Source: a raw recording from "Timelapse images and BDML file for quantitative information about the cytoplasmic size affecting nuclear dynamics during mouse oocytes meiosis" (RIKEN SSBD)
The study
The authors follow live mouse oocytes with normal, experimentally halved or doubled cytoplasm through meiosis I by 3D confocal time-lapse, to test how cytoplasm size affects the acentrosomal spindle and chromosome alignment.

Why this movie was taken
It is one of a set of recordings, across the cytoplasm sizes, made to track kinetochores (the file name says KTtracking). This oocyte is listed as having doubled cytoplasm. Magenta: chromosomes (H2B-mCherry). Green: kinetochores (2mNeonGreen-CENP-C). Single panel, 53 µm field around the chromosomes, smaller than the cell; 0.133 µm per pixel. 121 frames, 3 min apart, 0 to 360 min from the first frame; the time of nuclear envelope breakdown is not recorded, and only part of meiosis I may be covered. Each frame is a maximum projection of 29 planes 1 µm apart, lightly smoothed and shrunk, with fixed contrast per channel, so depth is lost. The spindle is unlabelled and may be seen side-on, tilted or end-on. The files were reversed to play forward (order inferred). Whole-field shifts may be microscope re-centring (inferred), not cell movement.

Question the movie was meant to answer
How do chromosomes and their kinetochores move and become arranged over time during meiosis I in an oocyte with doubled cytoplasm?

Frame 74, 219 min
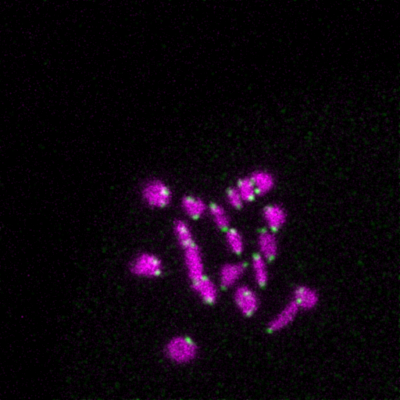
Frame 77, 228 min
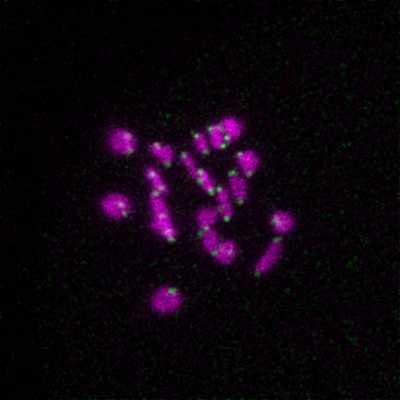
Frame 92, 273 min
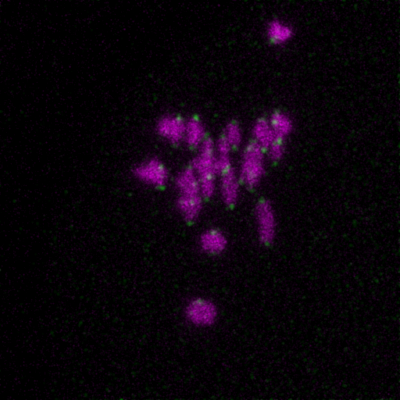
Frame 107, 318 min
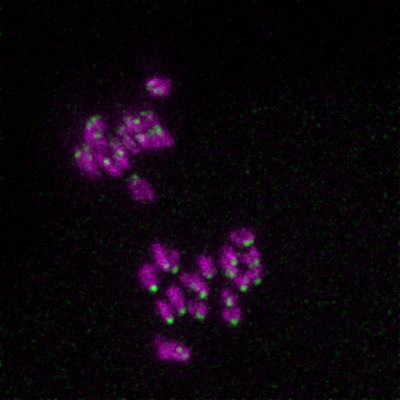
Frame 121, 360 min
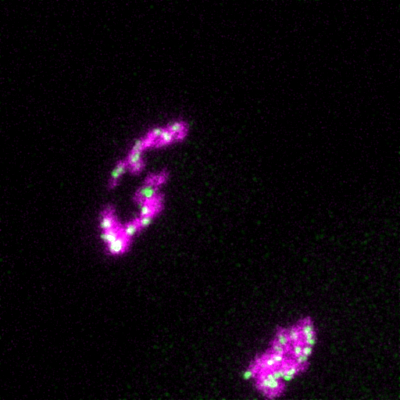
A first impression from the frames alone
Anaphase I starts with one unaligned bivalent beyond each end of the spindle, and each joins its nearer set apparently whole. Seen: outliers above and below the plate persist to 306 min, homologues are apart by 318 min, and no homologue is seen leaving either outlier for the far set before each merges with its nearer set. Established: homologues should go to opposite poles, and a few tensionless kinetochores may not block meiosis I. Inference: this would be double non-disjunction with one extra bivalent on each side. Chromosome number could look normal at 20 per set while both products are aneuploid, so simple counting would miss the error.

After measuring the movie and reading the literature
Two stray chromosome pairs probably stay unsplit
In one mouse egg cell given twice its normal cytoplasm, chromosome division began while one chromosome pair lay stranded beyond each side of the others, and each stranded pair appeared to go whole to the nearer side, although the final chromosome sets could not be counted.

The decisive tests, 3D kinetochore tracking and typing of the two products, cannot be run on these projections, and the final sets could not be counted. What follows concerns 2 of 2 outliers in 1 doubled oocyte.

The first reader's observation holds. Anaphase I begins at about 309 min with one bivalent beyond each face of the plate. For an hour before, they lie 16-21 um from the plate centre and 34-40 um from each other.

Several results say they did not divide. Before anaphase, CENP-C sits on the plate-facing side of both outliers in 20 of 20 frames, rather than stretched to opposite sides. A pole between outlier and plate with both homologues tied to it would explain this, but the spindle is unlabelled. Each outlier then closes on its nearer set while staying 24-31 um from the other, and nothing is seen to leave. In a fixed aperture the lower outlier keeps its share of total H2B (6.6-7.7% before, 6.0-6.7% after). The upper falls from 6.5-7.2% to 4.4% at frame 106 and returns to 5.9% at 108, never reaching half. At its lowest it is dimmer but not narrower, which suits defocus better than loss of a homologue, and it shows two kinetochore spots at 107-110.

Results against: the upper outlier's CENP-C ratio is 1.06 at 106, the lower's 1.3 at 104-105, and both are only about 1.1 against aperture-measured dyads at 107. The lower's CENP-C turns away from the plate centre after onset. The first reader also missed a lagging chromosome at 106-111, which appears as the upper outlier dims. It lies under the upper set, faces the upper pole and rejoins that set, so it is a poor candidate for a crossing homologue.

Projection could hide a homologue in depth or behind a set, and could mimic the upper's dimming; merging and saturation weaken everything after 109. I put double non-disjunction at about 72%.

Cause is untested. No other movie (0 of 4) shows such outliers at its end, but none is doubled and none follows anaphase. The probable source paper, unread, is summarised elsewhere as linking larger cytoplasm to a weaker checkpoint and segregation errors. Anaphase I with misaligned chromosomes and 4:0 non-disjunction by live tracking (nearest) are published. What is left is the coincidence of two such events at opposite poles, whose count-neutral result is arithmetic, not measurement.

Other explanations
A) The outliers are two univalents of one pair, segregating normally. Against: each has bivalent-sized H2B (about 140-242 v mean bivalent 133-149), about 20 bodies with each outlier single, two CENP-C spots on the upper. The 34-39 set spots do not exclude it. About 5%.
B) One homologue, most likely from the upper outlier, crossed unseen. For: it dims at 105-107, just as the laggard appears, and CENP-C falls to 1.06 at 106. Against: dimming without narrowing, recovery by 108, two spots at 107-110; the laggard appears about 16 um away under the upper set, kinetochore toward the upper pole, and rejoins the upper set. A laggard from the lower outlier would need that outlier to lose signal, and it does not. About 10%.
C) Sister predivision or a 3:1 error. Sister kinetochores are not resolved, so not excluded. About 10%.
D) Imaging artefact (splice, reversed order). Against: continuous frames and a normal sequence to two compact sets. About 3%.
Homologues that come apart but both go to the near pole are also non-disjunction and belong to the best explanation.

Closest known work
Nearest opened: PMC4507009 (passages read). Same: live kinetochore tracking in mouse meiosis I, and 4:0 non-disjunction of homologues (4/20 errors in aged BDF1, 3/13 in aged CD-1; 0/167 young oocytes with errors). Differs: age, not enlarged cytoplasm; passages read describe no opposite-pole pair of events. PMC7125192 (passages read): 15-21% of controls and 48-61% of extra-soft oocytes have misaligned chromosomes before anaphase I, still divide, and missegregate; differs in perturbation. PMC3898714 (passages read): meiosis I is unaffected by rare misaligned bivalents. PMC3220673 (start read): a single bivalent delays anaphase in halved oocytes; links size to checkpoint. PMC12800424 (passages read): source summary. PMC3370038 (abstract only): reciprocal aneuploid polar bodies, a different compensation. Left as new: only the coincidence of two such events at opposite poles in one enlarged oocyte.

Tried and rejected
Counting 20 v 20 in the final sets: not possible (overlap, saturation from 109). Set spot count: cannot separate 36 from 38. Comparison with dyads alone: rejected as decisive because apertures differ, neighbours contaminate, and chromosome sizes overlap; replaced by following each outlier in a fixed aperture. Univalents of one pair, and the laggard as an outlier's homologue: disfavoured, not excluded. Absence in other movies as evidence of a size effect: rejected, no comparable anaphase and one doubled oocyte. Two nearby papers had no matching passage on the source.

